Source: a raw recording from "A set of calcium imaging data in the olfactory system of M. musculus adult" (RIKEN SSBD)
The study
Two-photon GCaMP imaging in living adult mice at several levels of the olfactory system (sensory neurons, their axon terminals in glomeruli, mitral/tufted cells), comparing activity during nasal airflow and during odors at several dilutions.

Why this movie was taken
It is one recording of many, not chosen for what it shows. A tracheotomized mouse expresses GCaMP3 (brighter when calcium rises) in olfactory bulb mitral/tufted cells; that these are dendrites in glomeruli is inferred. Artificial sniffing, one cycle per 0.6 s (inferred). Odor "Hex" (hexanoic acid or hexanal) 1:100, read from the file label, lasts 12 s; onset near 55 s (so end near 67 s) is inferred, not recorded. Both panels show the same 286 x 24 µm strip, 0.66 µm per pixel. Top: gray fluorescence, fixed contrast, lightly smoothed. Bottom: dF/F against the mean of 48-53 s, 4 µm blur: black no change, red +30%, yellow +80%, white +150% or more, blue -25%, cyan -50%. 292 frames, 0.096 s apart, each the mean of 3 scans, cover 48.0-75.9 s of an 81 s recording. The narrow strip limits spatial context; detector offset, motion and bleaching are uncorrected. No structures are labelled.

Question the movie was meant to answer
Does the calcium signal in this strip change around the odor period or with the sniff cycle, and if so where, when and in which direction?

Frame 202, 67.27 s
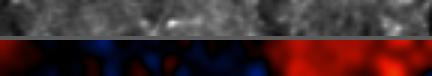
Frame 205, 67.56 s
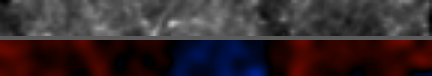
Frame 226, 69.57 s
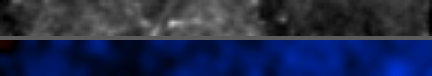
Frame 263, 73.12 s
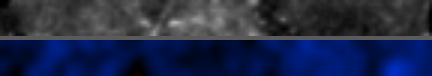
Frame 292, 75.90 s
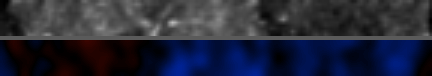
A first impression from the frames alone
The strongest odor responder loses its airflow beat after odor, while the far region keeps following the same air. The leading territory carried a roughly 3% sniff beat before the odor. It misses the beat at 67.46 s, which the far region keeps. It then stays about 10-12% below its pre-odor level with under 1% beat for several seconds, easing to about -5% with a faint beat by 75.90 s. The contact sheets from 69.48 to 75.04 s show it uniformly low while the far region swings around baseline, so airflow has not stopped. Established: prolonged odor can reduce sensory-neuron input for some time. Inference: odor and airflow share the same sensory input to this glomerulus, so strong odor use makes it temporarily deaf to air. Depressed terminals or lasting periglomerular inhibition would look the same. A third possibility is that lower resting calcium puts GCaMP3 on a shallower part of its cooperative curve and shrinks the reported beat. The notes say the loss recurs in three repeats.

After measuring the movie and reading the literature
Strong odor leaves one patch nearly air-deaf
In 4 of 4 repeats in one mouse field, the patch of olfactory bulb that answered a 12-second odor most strongly then fell below its resting level and kept only about 28% of its response to plain air puffs for the remaining 8 seconds, while neighbouring patches kept about 65-96%.

The first reader claimed that the strongest odor responder loses its plain-air beat after odor while a distant region keeps it. Missing tests first: there is no blank trial, no recording of sensory terminals, no known optical background, and only one field in one animal. The cause is therefore inferred.

What is seen holds in 4 of 4 repeats. In the strong territory the air beat keeps 0.28, 0.28, 0.26 and 0.29 of its pre-odor size; the far and middle territories keep 0.54-0.74 and a sliver at the right edge 0.96. In the main movie the colour panel gives a beat of 3.1% before odor, 0.6% just after and 1.3% at the end, on a level 9-11% below baseline. The sniff frequency does not change, so air still arrived.

Measurements against a simple reading: the beat is not gone. The comparison regions weaken too. The beat already drifts down before odor, to 0.71-0.87 within the pre-odor period. In the main movie alone the drop is p=0.095; the other three give 0.008. Loss does not scale with odor response left of the gap in any movie, and in the main movie the left edge responded almost as strongly as the silenced territory without losing its beat.

Could processing make it? Averaging three scans still leaves about six samples per sniff. Saturation is negligible and no frames repeat. Registration holds to half a pixel and sniff-locked movement is at most 0.22 enlarged pixel, though it may add a little at the steep right edge. The excerpt ends at 75.9 s, so full recovery is not seen. The uncorrected offset shrinks the colour-panel percentages; the gray panel gives the same reduction.

Temporarily reduced sensory drive is the best reading (about 55%). Baseline and beat fall together, basal glomerular calcium depends partly on airflow-driven sensory firing (PMC13116878), and long-odor habituation has been placed in the periphery (PMC4585128). The territory still beat at 32-37% of baseline during the last odor seconds in 4 of 4 movies, so strong drive still passed. Lasting inhibition (about 22%) would look the same. Indicator nonlinearity (about 15%) could shrink the beat if most remaining signal is background, but would not cause the undershoot.

The nearest opened paper, PMC4585128, shows habituation to odor, not to plain air. The probable source, Iwata et al. 2017, could not be read, so it may already plot this. The deciding test is terminal or glutamate imaging in the same glomerulus with blank-valve trials.

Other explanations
1. Lasting periglomerular or granule-cell inhibition, including at sensory terminals (about 22%). Not separable here. PMC8059884 found that mitral/tufted suppression usually comes with reduced glutamate input; this favours reduced input but allows terminal inhibition.
2. GCaMP3 nonlinearity shrinking an unchanged calcium beat (about 15% as main cause; probably contributes). With gray zero as true zero, F falls to 0.60-0.68, and a power law predicts a beat ratio of about 0.6-0.85. But the background is unknown: at about 0.05-0.07 gray units (dark gap 0.07-0.087; post-odor C 0.069-0.091) a constant fractional calcium beat would give 0.28. It would not explain the undershoot itself. Pre-odor level-versus-beat extrapolation did not settle it: one trial (15) predicts total loss, one (12) 1.3% against 4.3% seen, two predict 7-8% against 3.3-3.6% seen.
3. Focus shift, motion or bleaching (under 4%). Shift between periods at most 0.43 original pixel, structure correlation 0.91-0.98. The beat in x-shift is 0.01-0.22 enlarged pixel, too small to make the beats in broad regions. It may add a few percent of F0 to the right-edge sliver, whose border is steep, so that control is weaker than A or B.
4. Weaker airflow or general adaptation (real but partial): A and B fall to about 0.65, and part of that may be the pre-odor downward drift of the sham test.
5. Chance (under 3%): see the sham and window counts.

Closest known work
Nearest opened: PMC4585128. Same: mitral/tufted GCaMP glomeruli respond less for minutes after a long odor, and nerve stimulation still works, so the loss is peripheral. Differs: tested with odor, not plain airflow; no airflow beat or undershoot in the passages read. What is left as new: loss of the plain-air beat, together with an undershoot, in one territory beside neighbours that keep it.

PMC13116878 (opened): airflow-evoked sensory firing supports basal glomerular calcium; no sniff beat after odor in the passages read.
PMC8059884 (opened): below-baseline mitral/tufted suppression usually matches reduced glutamate, adaptation named as a possible cause; not a lost air beat after odor.
PMC3610170 (opened): sniff-by-sniff habituation during odor; no post-odor air beat in the passages read.
PMC7378796 (opened): respiration locking of sensory and projection neurons; no post-odor loss in the passages read.
PMC4672005 (opened): adaptation resembles lower concentration; no post-odor airflow test in the passages read.
PMC3027679 (opened): nasal flow and bulbar response; post-odor search words gave no match.
PMC3761593 (odor afterimage) and PMC4299258 (receptors underlie mechanosensitivity): not in the open collection, unread. The first could report post-odor suppression.

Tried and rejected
'Beat abolished': rejected, a small beat at the sniff frequency remains.
'Beat loss scales with odor response': rejected. The strip-wide correlation (rho -0.49 to -0.55 in movies 14, 15, 11; movie 12 was cut from the printout) comes from the C/D territory; left of the gap there is none in 4 of 4.
Colour-panel values above about +25%: my colour anchors compress the scale there, so large responses come from the gray panel (linear with decoded dF/F below 15%, r at least 0.995 where printed).
Extrapolating pre-odor beat against level: inconsistent between trials.

